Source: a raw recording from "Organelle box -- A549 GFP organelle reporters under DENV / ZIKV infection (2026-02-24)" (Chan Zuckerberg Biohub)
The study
Live A549 human lung adenocarcinoma cells, each well carrying one GFP-tagged organelle marker (six in all), were imaged in 3D every 6 h on a spinning-disk confocal, either uninfected (two replicate wells) or infected with dengue or Zika virus.

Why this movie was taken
It is one of nine fields from the dengue well (C3) with the VPS35 marker, in a collection made to follow organelles over time with and without infection; nobody chose it for what it shows. Left panel: GFP-VPS35, marking retromer/endosomes, as the archive's maximum projection, which may not span the cells' whole depth; gamma 0.7, fixed contrast, brightest parts can saturate. Right panel: label-free phase of the same field, one plane. Scale 0.352 µm per pixel. Only four frames, at 0, 6, 12 and 18 h after the first; filming began a few hours after virus was added, dose not given. No channel reports which cells are infected. Cells can move, divide or detach unseen between frames. Bleaching, drift and focus are uncorrected. Fields of one well may overlap and are not independent replicates.

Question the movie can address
Do the distribution or brightness of VPS35, or the cells' number and shape, change over 18 h in the dengue well, and how does this compare with the uninfected and Zika wells?

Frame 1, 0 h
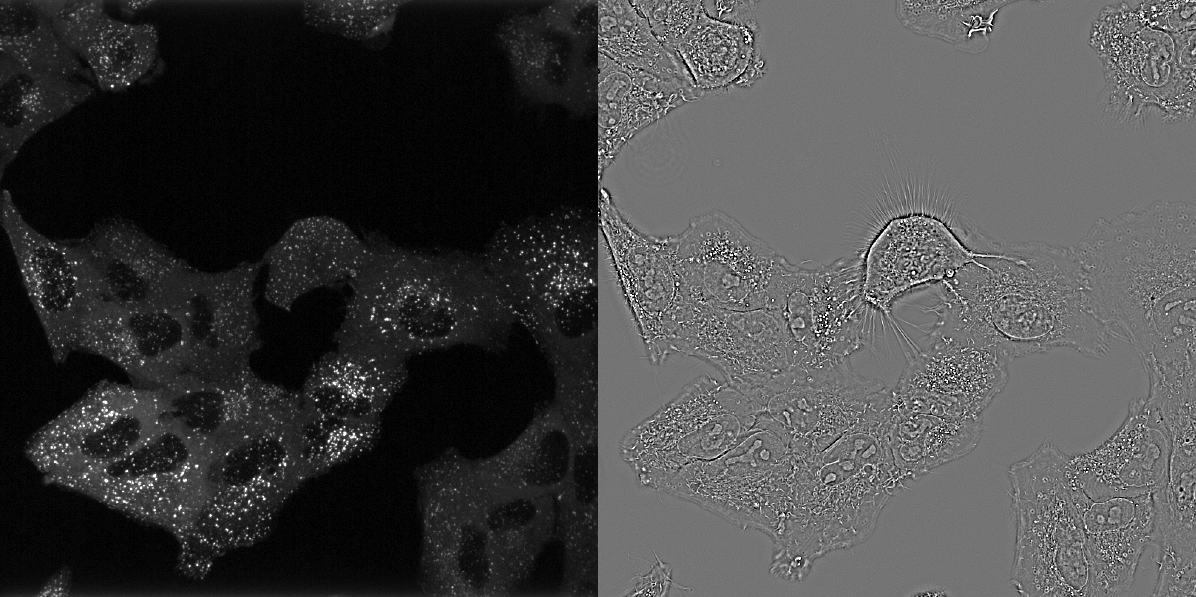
Retromer in these A549 cells is split between two pools: VPS35 on endosomes, seen as hundreds of discrete puncta, and a soluble pool that gives the cytoplasm its haze and is largely excluded from nuclei. Dots over the nuclear shadows are probably endosomes above or below the nucleus, merged by projection. VPS35 is the scaffold of the VPS26-VPS35-VPS29 trimer, which is known to be recruited from the cytosol by Rab7 and SNX3 and to rescue receptors from lysosomal degradation, sending them to the Golgi or plasma membrane. Dengue virus typically enters through endosomes, fuses in acidified ones and replicates on ER membranes, so the experiment asks whether infection disturbs this sorting system.

The cells are mostly spread in flat islands with open space around them. Neighbours already differ severalfold in punctum brightness, and some cluster their endosomes beside the nucleus, probably reflecting reporter expression and cell state as much as virus. One domed cell has pulled in its edges, leaving radiating retraction fibres; it shows scattered puncta and no clear nuclear shadow, so it may be entering mitosis, though simple retraction is possible. Virus was added hours ago, so this is not a pre-infection baseline, and nothing identifies infected cells.

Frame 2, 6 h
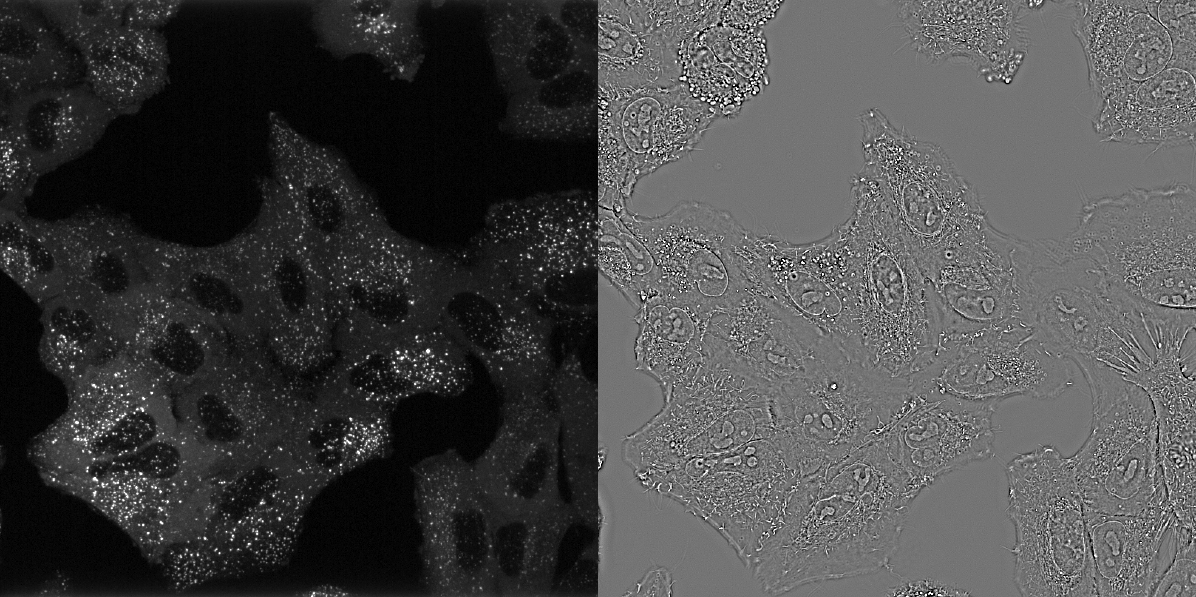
The dengue-well cells are still proliferating and spreading, and retromer stays on discrete endosomes. The domed cell is gone; beside its former position lie two flat neighbours with distinct nuclei and the same fine, scattered VPS35 puncta. They are probably its daughters, which favours mitotic rounding over simple retraction, though the division fell between frames. These cells and their neighbours have spread into the gap inside the island, presumably by lamellipodial crawling.

The two cells nearby with the brightest endosome clusters have shifted apart but keep large, bright puncta packed on one side of the nucleus. Such clustering usually reflects dynein-driven transport toward the microtubule-organising centre. Because bright and dim cells still coexist, and bright clusters were there at 0 h, this is not evidence of a dengue effect.

In the upper-left group, a cell that was already compact at 0 h has enlarged, now seems to hold two nuclei, and has gained a rim of refractile granules. Recent division, a binucleate cell or two overlapping cells would explain the nuclei; the granules could be blebs, lipid droplets or stress vacuoles. Another cell at the right edge now trails retraction fibres. Neither change identifies infection.

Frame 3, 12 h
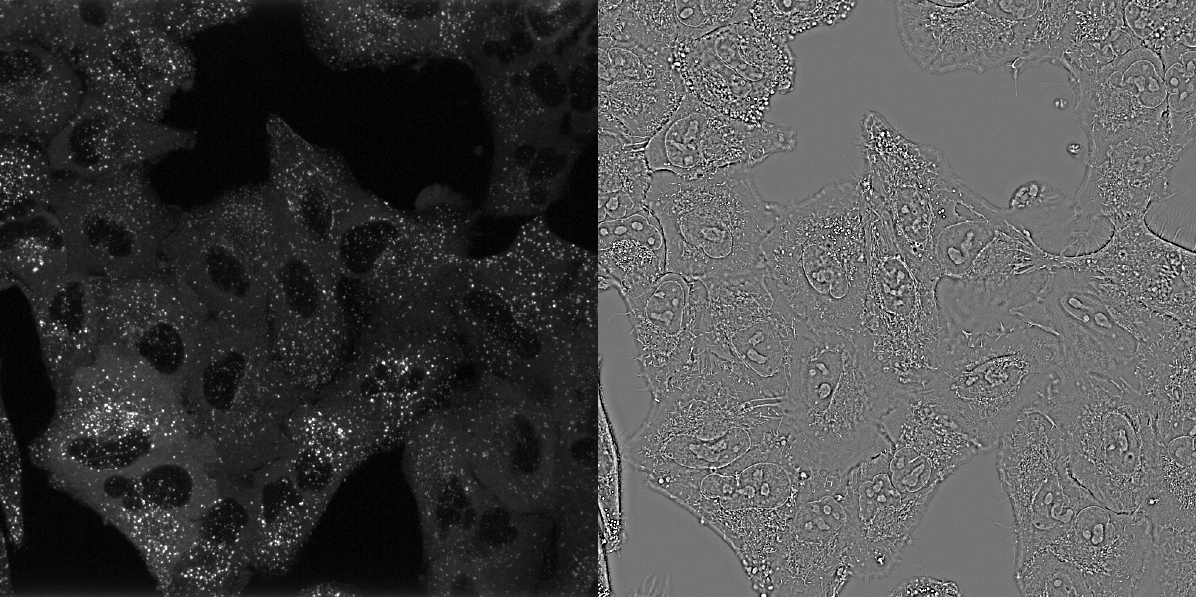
Retromer organisation holds through this interval, while the A549 cells go on filling their space: they cover roughly 85% of the field, against about 74% at 6 h. The central island already touched the cells to its right; now the notch between them has closed, and cells from the upper left extend into the upper gap. Crawling and spreading are the likely causes, perhaps with unseen divisions.

The two cells with bright clusters have rearranged their endosomes without losing them. In one, the tight cluster beside the nucleus has loosened into puncta around and over it; in the other, large puncta remain grouped but on a different side of the nucleus. Shifting dynein-kinesin balance, or the centrosome turning as cells reposition, could do this. Typical puncta there are about a fifth less intense, but spreading, focus or bleaching could explain that. Dim neighbours keep fine, scattered puncta and cytosolic haze.

The granule-rimmed cell in the upper left has spread further and still shows two intact nuclear outlines, making terminal damage less likely. No widespread loss is evident. Nothing here isolates a dengue effect; the uninfected and Zika wells are needed.

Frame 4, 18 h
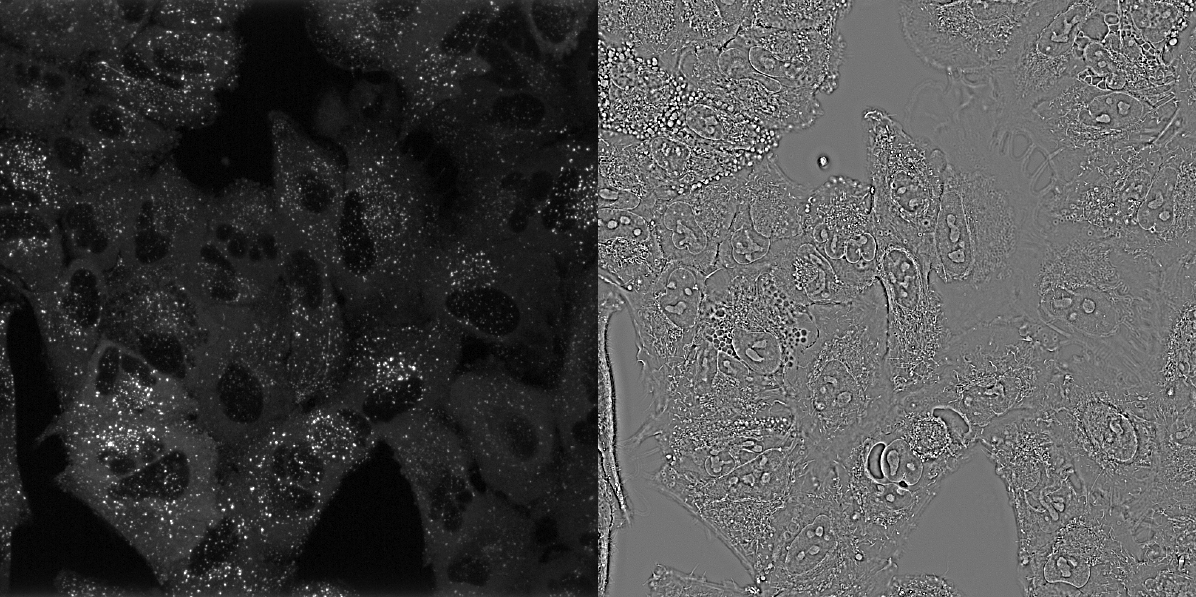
Retromer stays on discrete endosomes while the A549 cells nearly close the upper central gap, with thin, ruffled lamellae reaching into it from the right-hand group. Centre-right, a cell with a large oval nucleus now gathers its brighter VPS35 puncta in a cap beside that nucleus, leaving its spread periphery sparse; scattered puncta filled this region at 12 h. Inward, dynein-driven transport could do this, but cells moved too far in 6 h to be sure it is the same cell. Bright and dim neighbours still coexist.

The new change is in single cells. In phase, one left-centre cell has filled with round vesicles 2-3 µm across around an intact nucleus, and an upper-right cell is honeycombed with clear spaces. The left-centre vesicles exclude the VPS35 haze and show no clear VPS35 rims; they could be swollen endosomes, macropinosomes or lipid droplets. Near the lower gap, two crescent-shaped spaces about 13 µm long curve beside a nucleus and a rounded mass rich in VPS35 puncta. VPS35 haze is about fourfold weaker inside them than in nearby cytoplasm, so they are probably fluid-filled vacuoles, possibly around an engulfed cell. Below the upper gap, one nucleus is folded into about four lobes. Stress or infection could cause any of these, but none is widespread, and only the uninfected and Zika wells can tell whether dengue matters.

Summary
Retromer, scaffolded by VPS35, shuttles between cytosol and endosomes, where it is known to return receptors to the Golgi or plasma membrane (PMC6031384). In these A549 cells VPS35 stays on discrete puncta over a cytosolic haze from 0 to 18 h, with no general dispersal or collapse. Neighbours differ severalfold in brightness from the first frame onward. Some keep large puncta beside the nucleus, probably carried there by dynein; this clustering loosens or shifts in the centre by 12 h, and caps are again evident at 18 h.

Meanwhile the population grows and spreads, covering about 59% of the field at 0 h and over 90% at 18 h. A domed cell at 0 h is replaced by 6 h by two flat cells, probably its daughters. The upper central gap has narrowed greatly by 18 h, through spreading, migration and probably division. Individual cells change in phase: refractile granules rim upper-left cells from 6 h, and by 18 h one left-centre cell is packed with vesicles, an upper-right cell is honeycombed, and crescent-shaped, VPS35-poor spaces lie near the lower gap.

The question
The movie answers this for one field of the dengue well. VPS35 remains punctate and its haze is steady, with about 9 puncta per 100 µm² of fluorescent cell area at 0 h and 8 at 18 h. The brightest puncta lose about a fifth of their intensity, whereas fine puncta change little; flattening, bleaching, focus and projection could account for that. Coverage rises without widespread rounding or loss.

Other fields do not show a response unique to dengue. Two uninfected and two Zika fields also stay punctate, fill in, and end with 8 to 9 puncta per 100 µm², with their brightest puncta changing from almost nothing to about a tenth lower. A second dengue field loses almost no punctum brightness, so the larger fall here is not consistent across the well. Fields from so few wells cannot exclude a small effect. Without an early baseline or an infection marker, neither stability nor change can be assigned to dengue, and a response confined to few infected cells could be missed.

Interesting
1. *Granules in upper-left cells (6 to 18 h).* Refractile granules rim a cell with two nuclear outlines at 6 and 12 h, and crowd neighbouring cells more densely at 18 h. Cells with similar rims occur in uninfected fields, so dengue is not required. They could be blebs, stress vacuoles or lipid droplets, on which dengue capsid is known to accumulate (PMC2760139). Membrane and neutral-lipid dyes with viral NS3 or double-stranded RNA staining would test this.

2. *Vesicles, crescents and a lobed nucleus (18 h).* The vesicles could be swollen endosomes, macropinosomes or lipid droplets, and the crescents vacuoles, possibly around engulfed cells. Neither a vesicle-packed cell nor such crescents stood out in the two uninfected fields, but two fields are too few to call this infection. One nucleus is folded into several lobes; lobed nuclei also occur in Zika and, less strikingly, uninfected fields. Dextran uptake, LAMP1, membrane and DNA dyes, viral antigen and finer time sampling would distinguish these.

3. *Clustered, bright endosomes.* Large perinuclear puncta recur in a few cells, including some near the lower-gap crescents at 18 h, and also in uninfected cells. Reporter overexpression or altered endosome maturation could cause this; the pattern is clear, its cause is not. Endogenous VPS35, EEA1, Rab7 and centrosome staining, plus dynein inhibition, would test it.

